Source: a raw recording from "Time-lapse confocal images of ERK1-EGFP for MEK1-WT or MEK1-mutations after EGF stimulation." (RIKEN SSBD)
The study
Human HEK293 lines stably expressing HA-tagged MEK1 (wild type, the RASopathy-associated F53S mutant or the cancer-derived K57N mutant) and fluorescently tagged ERK1 were given EGF and imaged live. MEK1 phosphorylates ERK; the distribution of ERK1 between cytoplasm and nucleus is the readout of pathway activity.

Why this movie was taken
It is the K57N recording in a set of three, one field per genotype, each filmed on a different day, with no unstimulated recording. Grey is tagged ERK1; MEK1 is not visible. The tag is named as GFP but the files record a red channel, so the fluorophore is uncertain. Single panel, one focal plane, 20x/0.75 objective, listed as confocal but possibly widefield. 21 frames over 30.9 min: 0, 1.5, 3.0, 5.6 and 6.9 min, then every 1.5 min. EGF addition is not recorded; it is inferred to be at or near the start, probably at 5 ng/mL. Pixel size is uncertain (0.26 or 0.4 µm). Frames were probably auto-scaled one by one, so whole-field brightness changes, such as between frames 5 and 6, are not biology. The brightest pixels clip; there is no registration or bleach correction.

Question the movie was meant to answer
In MEK1-K57N cells, does the distribution of ERK1 between cytoplasm and nucleus change during about 30 min with EGF, and if so when and in which cells?

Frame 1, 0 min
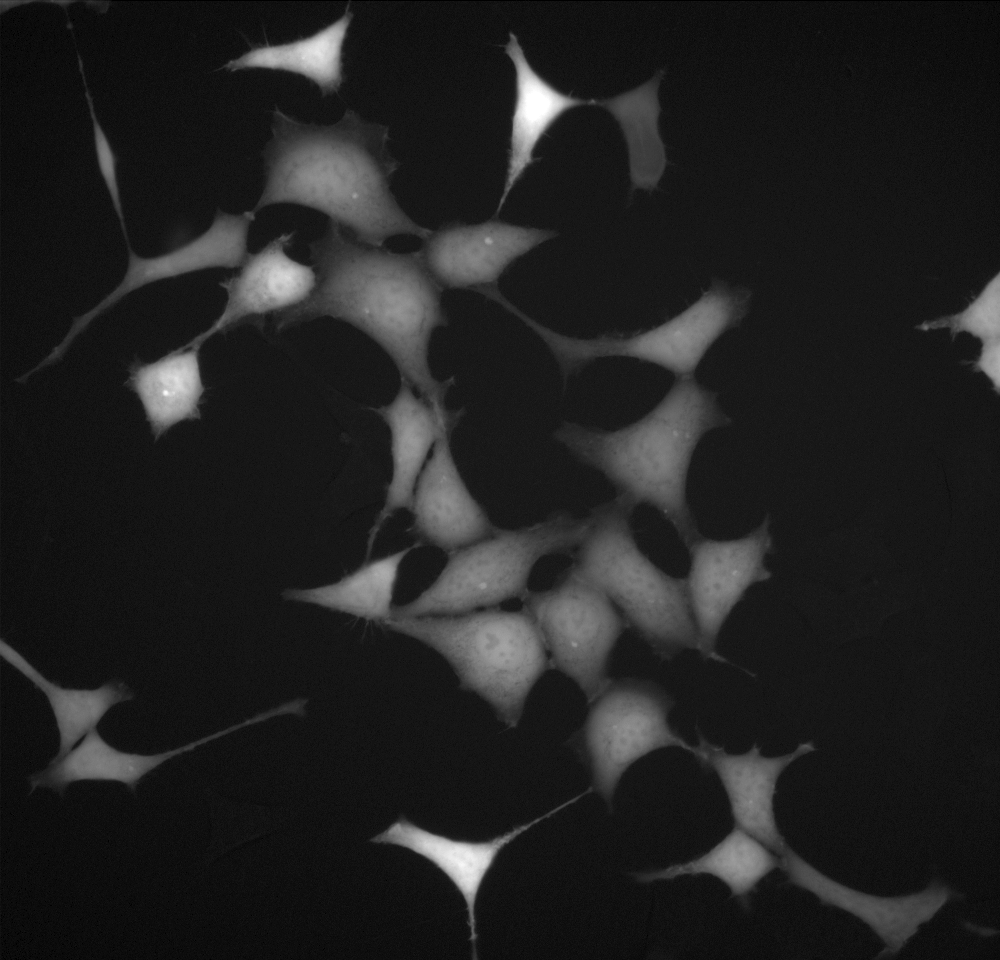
These HEK293 cells carry the core of the growth-factor response: EGF activates its receptor, Ras and RAF follow, and RAF phosphorylates MEK1, which phosphorylates ERK. In resting cells, MEK binds ERK and its export signal helps keep ERK in the cytoplasm. Phosphorylation loosens that hold, so ERK can enter the nucleus and act on transcription factors. K57N alters MEK1's inhibitory helix and, in other work, raises MEK phosphorylation even without a stimulus (PMC6081382), so the test is whether EGF can still shift ERK1 between compartments.

At this first time point ERK1 already occupies both compartments in most spread cells, running from cytoplasm into the nuclear region without a dark, ERK1-excluded nucleus. Several cells, such as the broad ones in the upper and lower clusters, are somewhat brighter over the centre, but the cell is thickest there, so this need not mean nuclear enrichment. The dim upper cell is the exception: a darker oval of nuclear size fills its lower arm, rimmed by brighter cytoplasm, so it probably still excludes ERK1. Elsewhere, basal K57N activity could explain the lost exclusion, as could tagged ERK1 outnumbering its cytoplasmic anchors, or EGF already acting. Expression differs widely between cells, so each must serve as its own reference. The cells are adherent and spread, with thin processes and spiky edges; the small bright puncta are unidentified, possibly ERK1 aggregates or vesicles.

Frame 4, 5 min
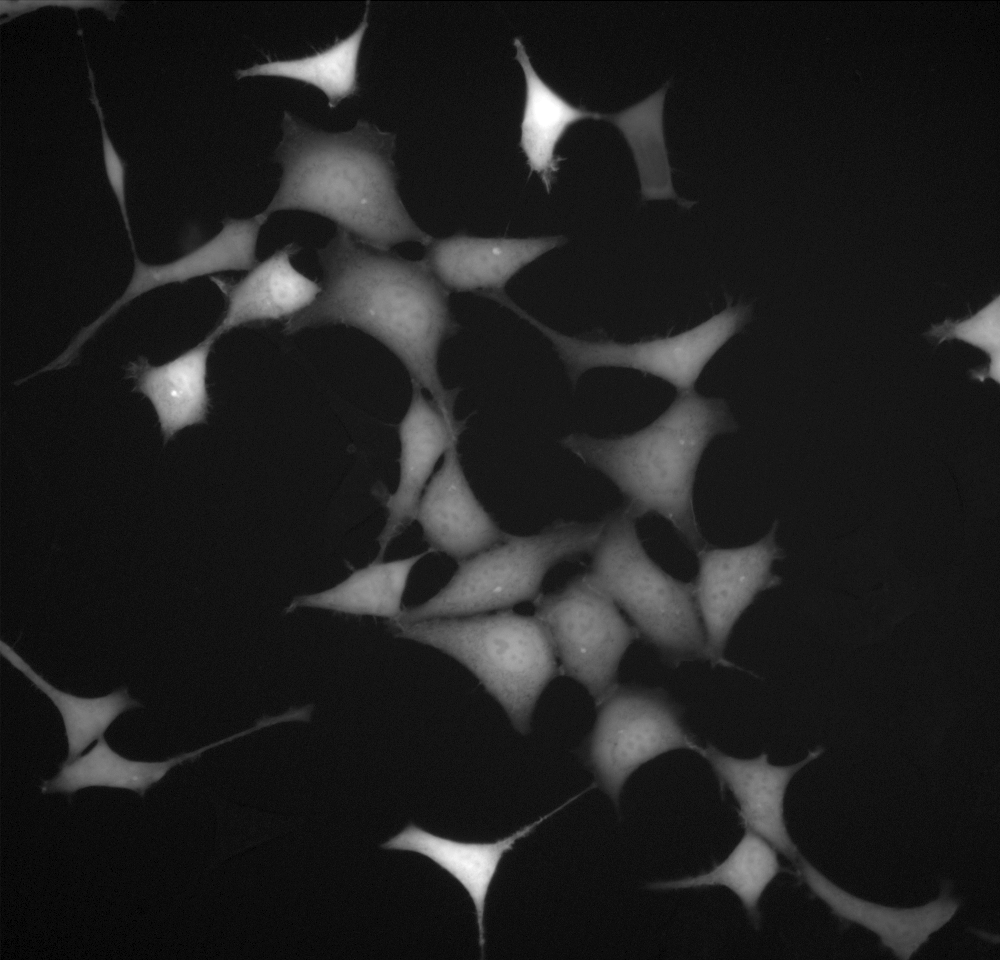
Over the first five minutes the cells remodel their edges more clearly than they redistribute ERK1. The brightest cell in the upper field loses its long tail: small protrusions sprout along it by about 1.5 min, it thins to a thread, and by 5.6 min it has pulled away from the elongated neighbour, leaving a blunt, spiky end. Loss of adhesion plus actomyosin contraction would probably do this. Its dim partner squares off its free end and extends a short side process, and the diamond-shaped cell on the left grows a tuft at one corner. EGF can drive such actin remodelling within minutes through Rac and PI3K, but without an unstimulated recording, ordinary motility explains it equally well. All the cells also shift together between 3.0 and 5.6 min, the one long interval, as handling of the dish might cause; EGF may have been added then.

ERK1 still fills both compartments in most cells. Nuclear signal relative to the surrounding cytoplasm stays flat in the cells with readable nuclei, and the dim partner still keeps its dark oval, about a fifth dimmer than the cytoplasm beyond it. The nuclear region looks slightly more distinct in the bright cell above the diamond-shaped one and in a round cell of the lower cluster, but focus or shape changes could cause that. A shared nuclear influx is not visible yet.

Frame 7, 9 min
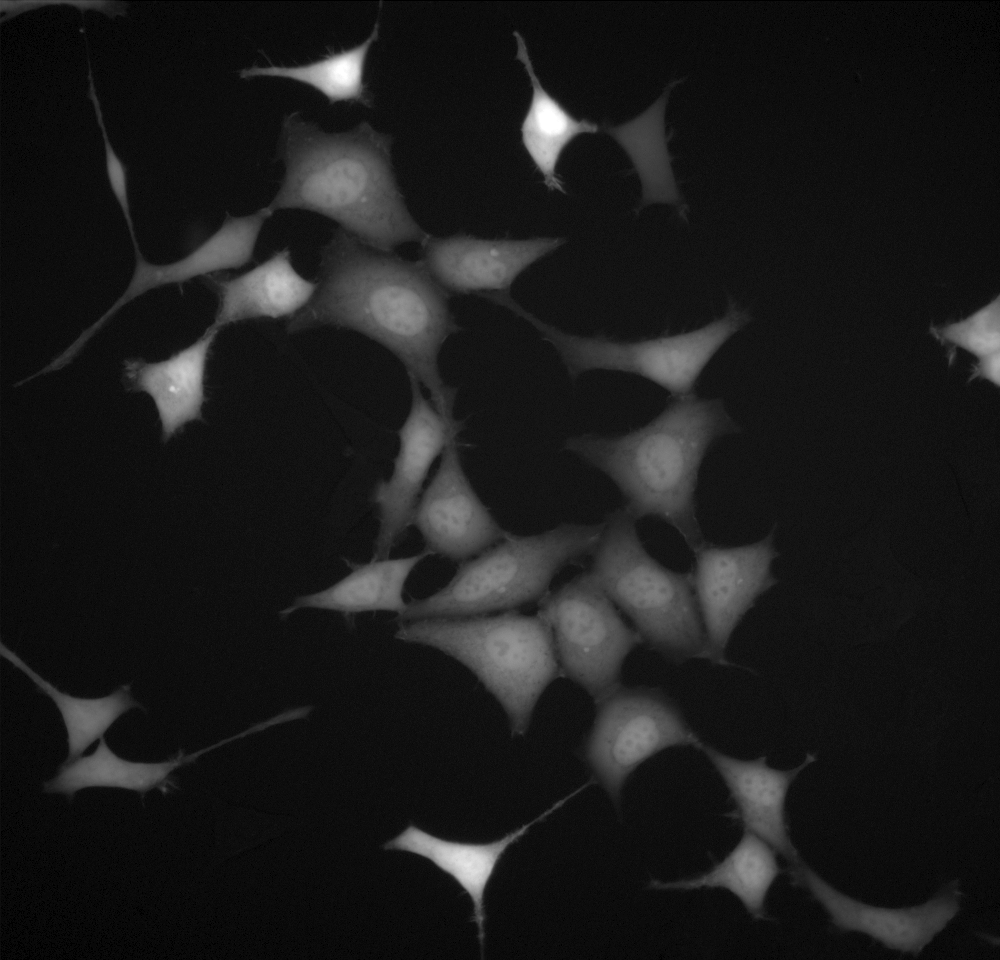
ERK1 now moves into the nucleus in most cells of the clusters, in a near-synchronous step. At 6.9 min the nuclei are only faintly distinct; by 8.4 min they stand out as ovals brighter than the surrounding cytoplasm, with nuclear signal up by roughly 30% relative to the cytoplasm around it. At 9.9 min most hold that level, though a few, such as the pear-shaped cell above the lower cluster, are already falling. Whole-field rescaling cannot create this shift within a cell, and slight refocusing would sharpen edges without readily explaining so broad a gain. The dark spots inside are probably nucleoli, where ERK1 is sparse.

Most likely, EGF pushed MEK1 activity beyond its K57N baseline, so newly phosphorylated ERK1 left its cytoplasmic anchors and entered through nuclear pores faster than it was exported. If so, basal K57N activity had not exhausted the response, which fits other cell lines, where EGF still raises ERK phosphorylation with activated MEK mutants (PMC6081382). The shared timing favours a common stimulus, though its exact addition time is unknown.

The dim upper cell joins in its own way: its dark oval, still present at 6.9 min, fills in by 8.4 min, so ERK1 there goes from exclusion to parity instead of from parity to excess. The two broad upper cells, most of the lower cluster and the cells at the lower right show the gain clearly; the large triangular cell gains little, and the lower-left pair shows no readable nuclear change. Clipping may hide it in the brightest cells.

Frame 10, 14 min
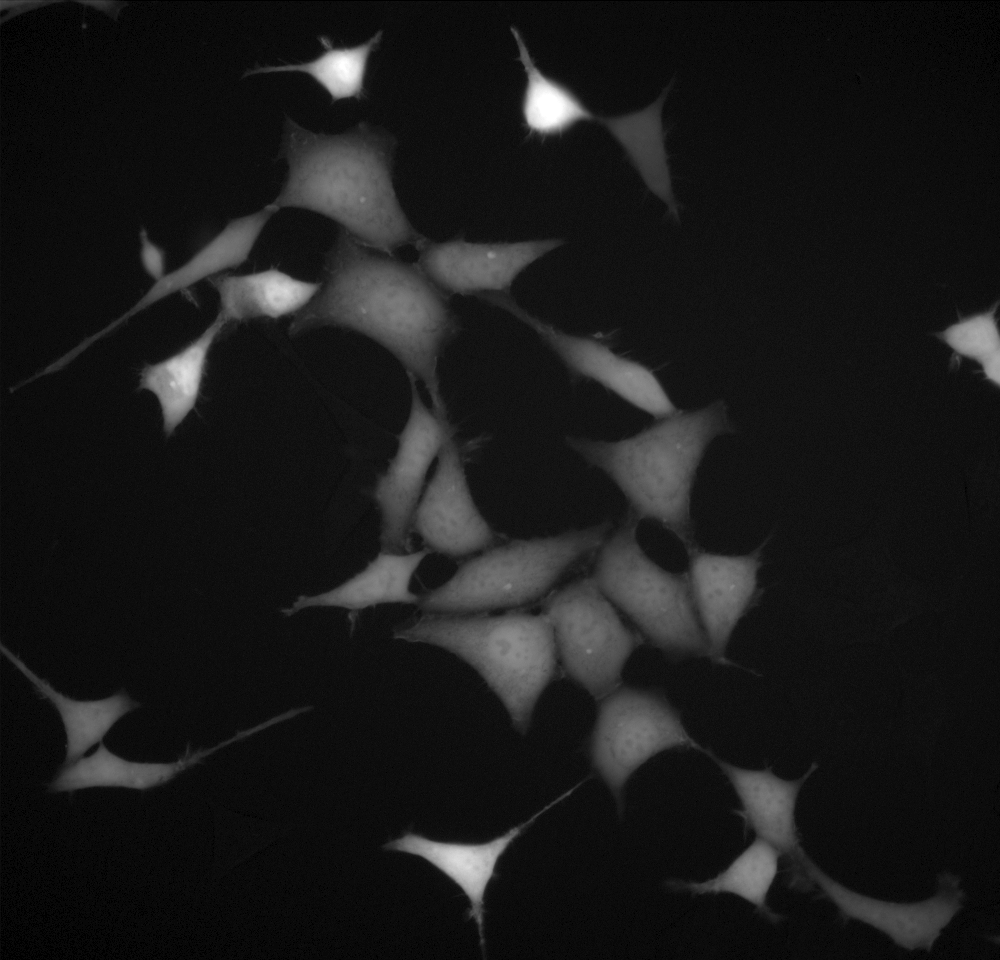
ERK1 now leaves the nucleus almost as synchronously as it entered. The nuclear ovals in the two broad upper cells and across the lower cluster fade sharply by 11.4 min and almost merge with the cytoplasm by 12.9 min, changing little afterwards. Puncta and cell edges stay crisp, so defocus is an unlikely cause. Nuclei return to near parity rather than exclusion, much like the start; the large triangular cell of the lower cluster keeps a faintly distinct nucleus.

The pulse probably ended because phosphatases dephosphorylated ERK1 while feedback onto SOS and RAF, and receptor internalisation, reduced input, letting export and cytoplasmic anchoring win. K57N therefore does not hold ERK1 in the nucleus. In other work this mutant remains RAF-responsive, which fits, but localisation does not measure remaining ERK activity.

Some cells also retract: the brightest upper cell loses its lower tuft and rounds, the elongated cell on the right withdraws its leading extension, and the thin left cell loses its long thread by 14.4 min. Contractility may drive this; a link to ERK is unproven.

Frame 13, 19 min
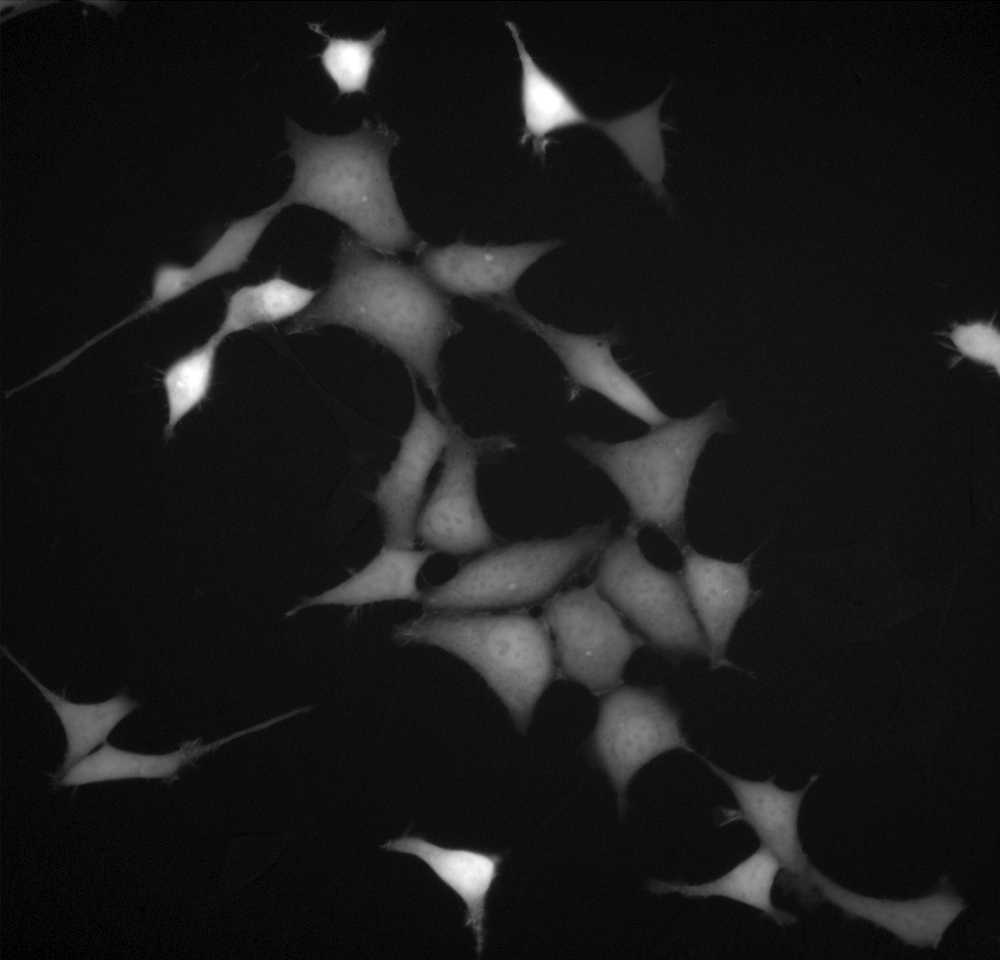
ERK1 stays near its starting balance between nucleus and cytoplasm in most cells, so the early nuclear pulse has no shared second wave by 19 min. The two broad upper cells and most of the lower cluster barely change, and the large triangular cell keeps its faint nucleus. The pear-shaped cell above the cluster is the exception: its nucleus brightens again from about 16 min and stands out at 17 to 19 min, regaining nearly half of the contrast it gained in the first pulse, although the cell is also reshaping. A few others, including the upper cell of the lower-right pair, do so more faintly. Import and export have probably reached a new balance in most cells, with ERK1 molecules still shuttling and occasional cells receiving a brief further push; this does not show that ERK activity is back to baseline.

The cells keep remodelling individually. The small uppermost cell withdraws its side process and rounds, the three-armed bottom cell detaches its long arm from a neighbour and pulls it in between 14.4 and 17.4 min, and the diamond-shaped cell contracts. Their brightening probably reflects greater thickness, not new ERK1. Meanwhile, the brightest upper cell regrows a basal tuft and the pear-shaped cell extends a side protrusion, so retraction is not a uniform response. Local actin assembly and contractility probably drive this; a link to EGF remains unproven.

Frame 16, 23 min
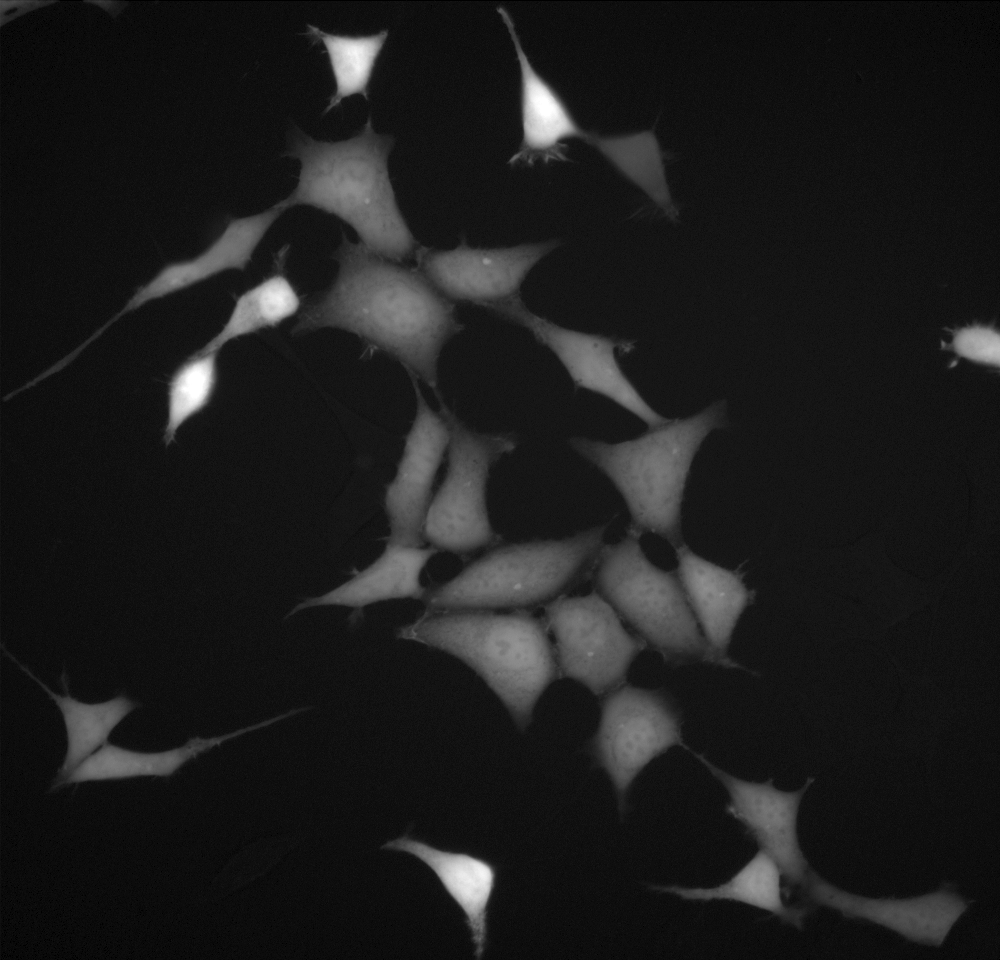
ERK1 stays close to its starting balance in most cells, with no second shared pulse. The pear-shaped cell's renewed nuclear enrichment fades by about 22 min, so it lasted only some five minutes. In the lower of the two broad upper cells the nuclear oval looks slightly clearer at about 22 min, but this is at most a tenth of its first pulse, and the upper broad cell and the large triangular cell vary by as little. Variation that small could come from slight refocusing or shape change as readily as from import and export. The bright cell above the diamond-shaped one shows the sharpest nucleus, but it also withdraws its pointed tip from the broad neighbour and blunts around the nucleus, so thickness confounds that reading.

Several retracted cells now spread again. The uppermost cell opens from a rounded body into a wedge and extends a lower process, the brightest upper cell widens its basal tuft into a spiky fan, and the thin left cell flattens its bulge. Actin-driven protrusion and renewed adhesion probably explain this, so the earlier rounding was reversible.

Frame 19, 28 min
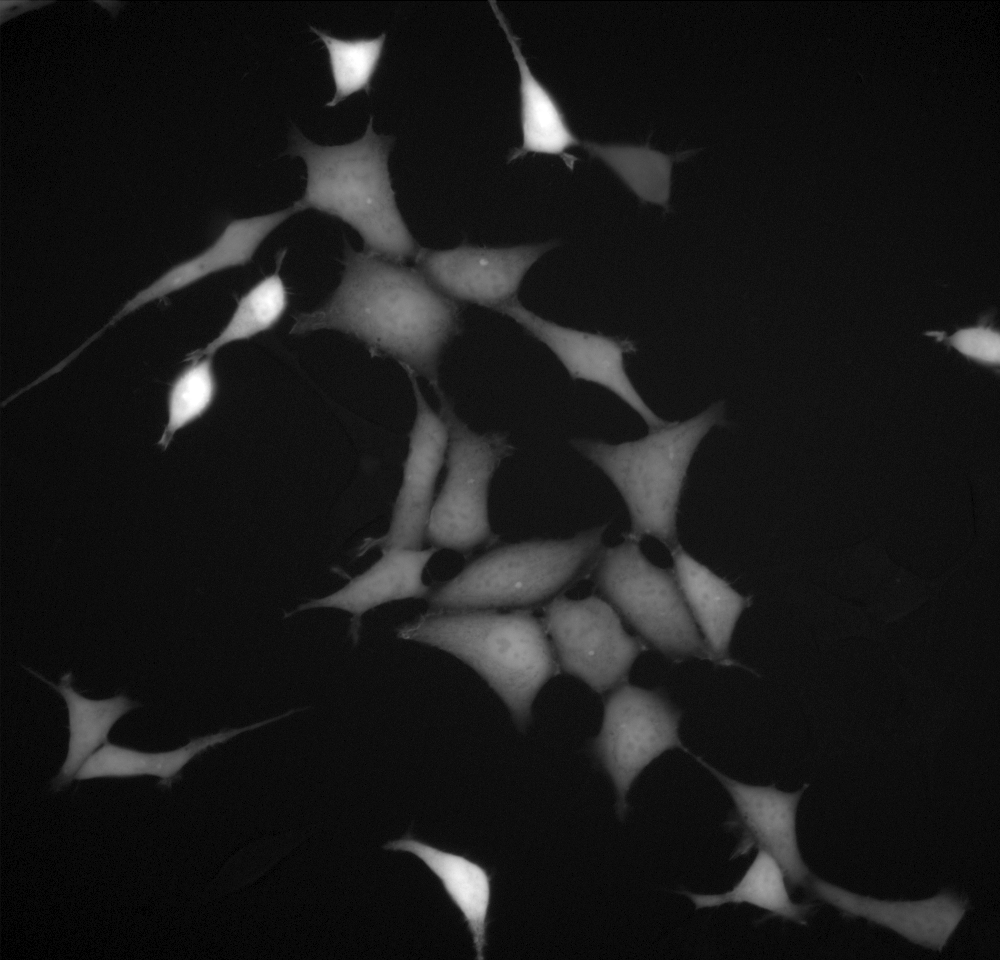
ERK1 stays near its starting balance between nucleus and cytoplasm, and still no second shared pulse appears. The two broad upper cells hold steady at 26 to 28 min, and the large triangular cell keeps its faint nucleus and visible nucleolus. The bright cell above the diamond-shaped one keeps a discernible nucleus, but its outline softens from 25 min as its blunt end tapers again, so shape probably contributed to the earlier sharpness. Import and export therefore appear balanced in most cells, although ERK activity itself remains unmeasured.

The cells keep exchanging protrusions for retractions. The dim upper cell pulls in its lower tail and extends a side process, while its bright neighbour reduces its basal fan to a few prongs. The lower broad cell pushes out a ruffled left corner, and small dark, ERK1-excluding spots appear inside its lower edge beside another small ruffle; these may be fluid-filled vesicles. The lower-left pair shortens a thread. Local actin assembly and contractility probably drive these changes without any matching ERK1 shift.

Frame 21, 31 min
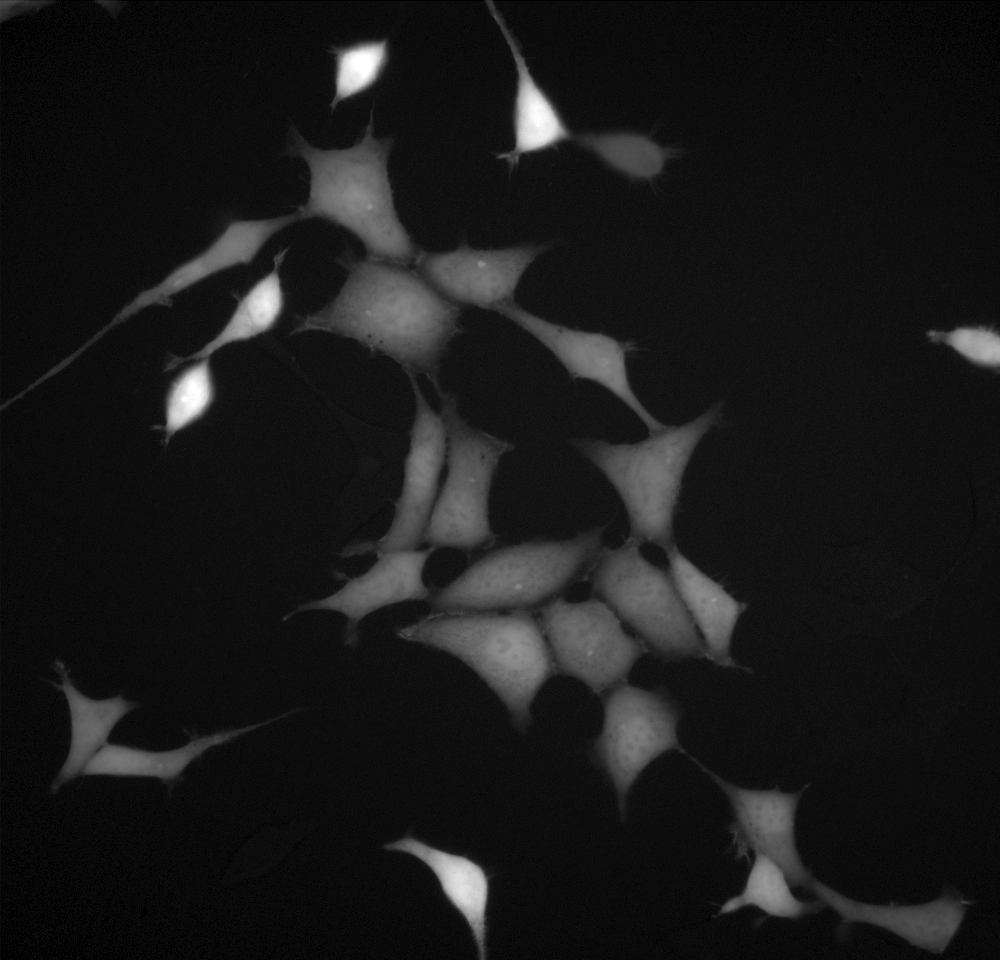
ERK1 ends the recording near its starting balance in most cells, with no second shared influx. The broad upper cells keep diffuse centres, and the large triangular cell's nucleus is, if anything, softer. One cell departs from this: the upper cell of the lower-right pair lights up its nucleus again at about 29 min, with a sharp border against the cytoplasm and nearly half of its first gain, then begins to fade. An isolated late enrichment like this, with neighbours unchanged, probably reflects that cell's own signalling, though it is also reshaping. In this K57N field the clear shared response is therefore one pulse, visible at about 8 to 10 min and largely gone by 13. This shows a transient shift in location; it cannot show whether ERK activity persisted.

Small dark, ERK1-excluding spots now stand out in the lower broad cell, in the pear-shaped cell beneath it, and in the upper cell of the lower-right pair, each close to a ruffling edge. These are probably fluid-filled vesicles, possibly macropinosomes formed as ruffles closed, though a fluid tracer would be needed to confirm uptake.

Elsewhere, the uppermost cell withdraws its corners into a spindle and the dim upper cell rounds, leaving fine spikes that may be retraction fibres. Adhesion release and contractility probably continue without nuclear ERK1 accumulation.

